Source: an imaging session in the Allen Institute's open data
# A picture leaves a minutes-long trace in deep visual cortex

A mouse watches one photograph flash again and again, and licks for water when a different one appears. To do this it needs to remember a picture for half a second. The excitatory neurons recorded here, deep in its primary visual cortex, showed a trace hundreds of times longer. A picture returning after less than 30 seconds activated about 6 of the 125 cells. A picture returning after more than four minutes activated about 16; a stricter count gives 3 and 6. And because the mouse had never seen these photographs before, the session also caught a first sight of each, which drove a few cells into barrages that soon disappeared.

A large response did not guarantee a lick. The picture the mouse missed most often was the one that drove these cells hardest. This patch of cortex reported what was on the screen and how fresh it was, and said much less about what the animal would do.

## The circuit and the experiment

Primary visual cortex receives the eye's signals through the thalamus, mainly in layer 4. Layer 5, just below, sends results to other cortical areas and to subcortical centres that guide movement. The cells studied here lay 375 micrometres down, probably near the border of those layers. They carried the calcium indicator GCaMP6f, which brightens when a neuron fires, and were imaged 31 times a second. An "event" below is a detected calcium transient, most likely a short burst of spikes. Its size is the fractional brightening, ΔF/F. "Activity" and "response" mean summed event size unless stated otherwise. Glow from the neuropil, the surrounding axons and dendrites, can tip a small signal into counting as an event. "Cleaned fluorescence" has that glow subtracted.

The mouse, a 100-day-old male, head-fixed but free to run on a disc, had learned the task with other pictures. On this day it met eight new ones. Each flash lasted 250 ms and was followed by 500 ms of grey. One picture repeated, typically 15 times, before another took over; I call such a series a showing. Occasionally a flash was left out. Grey screens preceded and followed the hour-long task, and a film ended the session.

For 50 minutes the mouse ran almost constantly and caught 154 of 174 changes, while also licking at about 13% of repeats. Then it quit, and missed all 57 remaining changes. All measurements come from this one session in one animal.

## 1. A few cells answer each flash

While the mouse worked, the median cell produced 1.7 events a minute. A typical event measured 14% ΔF/F, and larger isolated ones decayed by half in about a quarter of a second. Sizes were very unequal: the largest tenth of events carried 44% of all activity, and twelve cells carried 42%.

A repeated flash activated 2.5 cells on average, or 2% of the population. A change activated 10.5, with events that were no larger. The circuit thus marked a change by recruiting more cells, though only about twice as many when judged by clear rises in cleaned fluorescence.

Of the 125 cells, 103 distinguished among the pictures, and 67 of these had just one picture that drove them above half their maximum. They were unreliable, with the median selective cell producing an event on only 8% of flashes of its favourite. Together they were precise. Their cleaned fluorescence identified the picture on 92% of held-out repeats and 98% of changes, against a chance level of 12.5%. Events alone gave 64% and 91%, so much information lay in signals too small to count as events. Some of it may come from the neuropil, which alone identified 88% of repeats. One possible explanation for the sparseness is that inhibition holds most cells below the threshold for bursting, where a modest gain in input can recruit many at once.

## 2. Each picture leaves a trace that fades over minutes

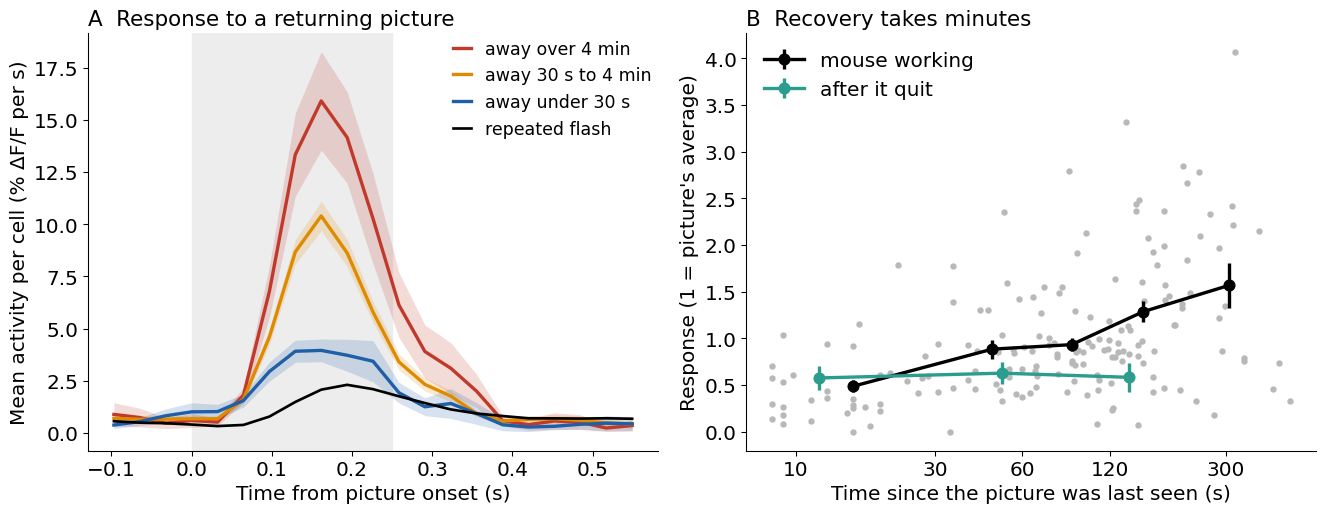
Because the pictures came in shuffled order, each returned after absences ranging from eight seconds to eight minutes. Across 172 returns, the response to the first flash grew with the absence. Relative to each picture's average, it was 0.49 after less than 30 seconds, about 0.9 after 30 seconds to two minutes, 1.29 after two to four minutes and 1.57 after longer (shuffle test, p < 0.001). An ordinary repeat scored 0.29. A picture that came back quickly was therefore treated more like a repeat than like one long absent.

Recovery had a time constant of roughly two minutes, with a plausible range of one to six. Absence predicted 19% of the variation in held-out responses. Again recruitment did most of the work: the number of active cells rose 2.6-fold, while event size rose by less than a fifth. Twenty-five cells showed the effect individually, where chance would give about three, and one showed the reverse.

The trace belonged to the particular picture. The history of the outgoing picture had no effect, and neither running speed nor pupil size varied with the length of absence. The effect was present within 200 ms, before licking, and in both halves of the working period. Its size depends on the measure, however. It was threefold in events, 1.4-fold in the neuropil and twofold in cleaned fluorescence, where further recovery after the first minute was uncertain. It was clear for five pictures and weak or absent for three.

Other work has explained this task with synapses that weaken with use and recover with a time constant of 1.5 seconds (Hu et al., 2021, PLoS Computational Biology). Such synapses would have recovered before even the shortest absence here, so a much slower process must also operate. Layer 4 responses are known to decline over minutes in a way that requires cortical NMDA receptors (Chaloner and Cooke, 2022, Frontiers in Cellular Neuroscience). Populations in this area also respond more to rarer stimuli (Tring et al., 2023, Nature Communications). My guess is that each showing slowly depresses the synapses it uses, or strengthens inhibition matched to them. The session cannot tell whether time itself or the intervening flashes erase the trace.

## 3. The first sight of a picture is different, and the difference is brief

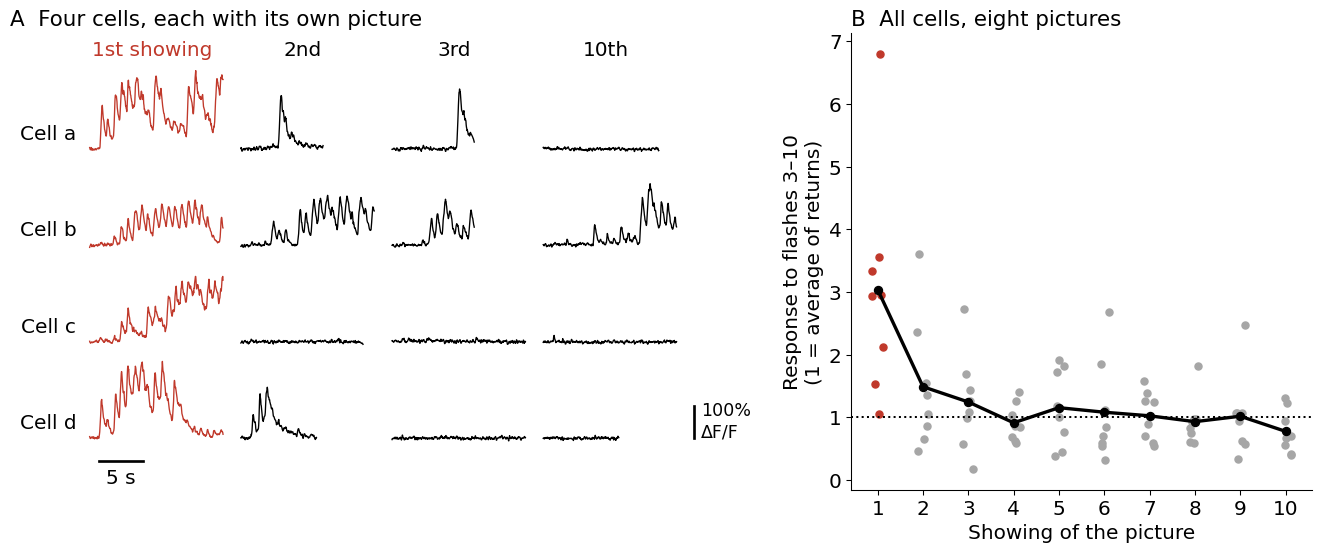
The very first flash of a new picture activated 22 cells on average, and activity stayed high as the picture repeated. Over flashes three to ten, the first showing evoked 3.0 times the activity of later showings. The second evoked 1.5 times, the third 1.2, and by the fourth the excess had gone. Even a four-minute absence restored this sustained response only to 1.3.

Five cells supplied 74% of the net excess. Cell a in the figure fired on all 25 flashes of one picture's first showing, reaching 250% ΔF/F, then on just 14 of that picture's remaining 431 flashes. Cell c built up over successive flashes instead of adapting. Not all such cells fell quiet: cell b kept answering its picture on later showings.

Pictures returning during the opening seven minutes scored only 1.0, which argues against general excitement at the start of the task. It does not exclude it, because six of the eight debuts came before any return, five of them with a free drop of water. The two later debuts both opened strongly, activating 28 and 38 cells, but their sustained responses scored 1.0 and 6.8, the latter mostly through one cell. The mouse ran more slowly during first showings, but the threefold difference survived matching for speed. Among the 100 most stably imaged cells the excess was 2.1-fold, and only marginally above the early returns (p = 0.06).

In the upper layers, novel pictures are known to drive more activity than familiar ones, both in excitatory cells and in VIP interneurons, which can release excitatory cells from inhibition (Garrett et al., 2020, eLife). Such a release could let a few well-matched cells escape into repeated bursting. That is a guess, since no interneurons were recorded. What the session shows is that the most intense responses to new pictures lasted only one or two showings.

## 4. The change response does not settle what the mouse does

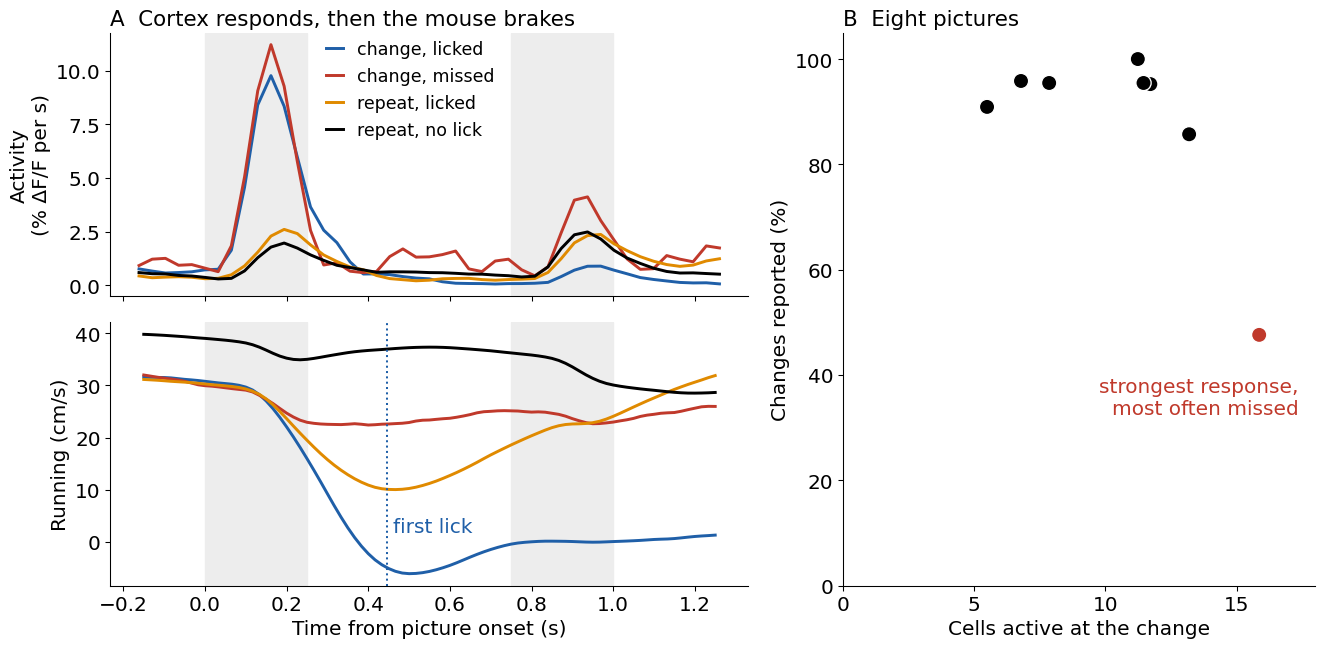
Cortical activity rose within 100 ms of a change and peaked at about 160 ms. The mouse began braking at about 150 ms, and its first lick came at a median of 446 ms. Movement therefore started some 300 ms before the lick, only just behind the cortical response. Even on repeats that it let pass, the mouse slowed slightly, as if preparing to stop at every flash. Braking for a change was clearly harder by 200 ms.

Missed changes activated as many cells as detected ones, 11.3 against 10.2. One picture accounted for 11 of the 20 misses. The mouse caught it 48% of the time, against 94% for the other seven, yet it evoked the strongest response of all, 16 cells per change. Long absences did not help either. The mouse licked at 32 of 34 quick returns, which evoked the weakest responses, and at 13 of 18 returns after more than four minutes.

A link appeared when like was compared with like. Within pictures, responses on misses were 0.77 of those on hits (95% interval 0.56 to 1.00), and 0.6 (0.4 to 0.8) once absence was also allowed for. Before 261 mistaken licks at repeats, the early response was 22 ± 9% larger than on comparable repeats without a lick. But a real change raised that early response fivefold. On a scale where 0.5 is chance and 1 is perfect, the cells predicted mistaken licks at 0.56 from events and 0.63 from cleaned fluorescence. Running, pupil, picture and timing within the trial predicted them at 0.81, and the cells added almost nothing to that.

Mistaken licks probably arose from the animal's own timing, with a flash serving as the trigger. Detection presumably draws on far more cortex than this patch, which sees only part of each picture.

## 5. Responses dip during drinking, and changes stand out less after quitting

The flash after a successful lick arrived while the mouse was stopped and drinking. It evoked only 0.35 of the activity of an ordinary repeat, and two flashes later activity had rebounded to 1.6. After a missed change, the second flash evoked 1.4. Adaptation alone cannot produce this dip, since the visual sequence was the same on hits and misses. The dip remained when the eye held still. It was much shallower in cleaned fluorescence (0.87 after hits, 1.44 after misses), so counting only events probably exaggerates it. Unrewarded licks at repeats brought no dip, which points to the full stop, the drinking or the reward itself.

Once the mouse quit, repeats evoked about as much activity as before, but the advantage of a change fell from 3.5-fold to 1.7-fold. The dependence on absence could no longer be detected, as the green line in the first figure shows. Each doubling of absence had added 0.23 ± 0.04 to the relative response; now it added 0.02 ± 0.06. Allowing for the smaller responses to all changes, that loss is only marginally significant (p about 0.05).

My guess is that the slow trace shows best in an alert, active cortex, perhaps through modulators such as acetylcholine or noradrenaline. But quitting also brought stillness, probable satiety and an hour's familiarity. The advantage of a change had already slipped to 2.6 in the last ten minutes of work. After quitting, the mouse ran through only eight changes, too few to separate movement from motivation.

## 6. Setting off excites the cells far more than fast running does

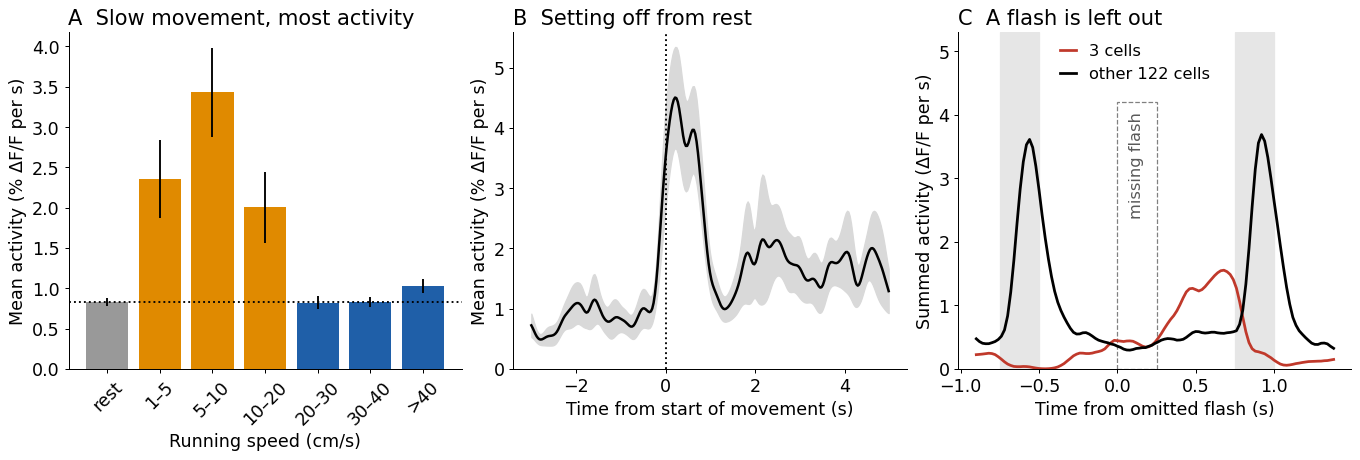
Running is known to increase visual responses in layers 2/3 and 4 (Pakan et al., 2016, eLife). Here the increase was concentrated at low speeds. The last half hour of the task held both rest and running. Away from licks, activity during slow movement, below 20 cm/s, was 3.0 times that at rest. At higher speeds it was only 1.1 times, or 1.4 in cleaned fluorescence. Allowing for the picture, its number of repeats and the time in the session, 31 cells were more active during slow movement than at rest, and none was less active. Fast running quietened 20 cells relative to slow movement, but none relative to rest.

Setting off was especially potent. On 31 occasions the mouse moved after at least four seconds of rest, and activity rose about fivefold in the first second. The rise began at about the moment the disc turned. It also occurred on the six starts in front of a blank screen, so it did not need a picture.

That need not make it a motor command. The eye shifted on 24 of the starts, and these brought a 6.6-fold rise, against 1.9-fold on the other seven. Eye shifts in a resting mouse raised activity 2.5-fold, and without eye shifts the threefold gain of slow movement shrank to about 1.5. Arousal, a signal accompanying eye movements, or the scene sweeping across the retina could each contribute.

## 7. Three cells fill the gap when a flash is missing

The 166 omitted flashes drew no general response. Three cells, however, climbed through the lengthened grey interval until the next picture cut them off, as the last panel above shows. Late in the gap they were 5.7 times as active as in a normal interval, and supplied 70% of all activity. Each fired on only 23 to 31% of omissions. The same three stood out in separate halves of the trials, although two lay at the edge of the field, where measurement was less stable.

These cells need not be signalling a broken prediction. All three were among the four most active cells during the closing five minutes of grey, when no flash was due. Pictures probably inhibit them, and a longer pause lets them escape. They were two to three times as active late in the gap as on that steady grey, so a rebound, or some expectation, may add to the escape.

The mouse licked at only 2% of omissions but at 53% of the flashes that followed, although those flashes were never changes. This pattern is known, and is expected if recovery from adaptation makes the old picture seem new (Hu et al., 2021). Support here was modest. The early response after a gap was 67% larger in events, far short of a real change, and not reliably larger in cleaned fluorescence.

## 8. A film brings out different cells

The closing film drove 2.9 times the activity of the last ten minutes of flashed pictures, and 87 cells followed it reproducibly across ten repeats. Pictures filled the screen only a third of the time, however, and against the flash responses themselves the film's advantage was 1.6-fold. The increase was already there on the first repeat, when the mouse barely moved. A cell's activity during the task said nothing about its activity during the film (rank correlation −0.04). By comparison, cells largely kept their ranks from working to quitting (0.72) and between film repeats (0.76).

The quiet cells of the task were thus capable of vigorous firing. Eight still pictures probably lacked the features or the motion they preferred. Because cells are found by their activity, those silent in both conditions would be missed, which could hide a weak positive correlation.

## What remains uncertain

The tissue slid sideways by about four cell widths during the session and brightened by 19%. Activity on the grey screen was six times higher at the end than at the start, and drift cannot be separated from a real change there. Comparisons between early and late periods therefore deserve caution. The minutes-long trace is the most secure result, because short and long absences were interleaved and it held in the stably imaged cells. Whether it is made in these neurons or inherited from their inputs, and whether it persists once the pictures are familiar, this session cannot say.

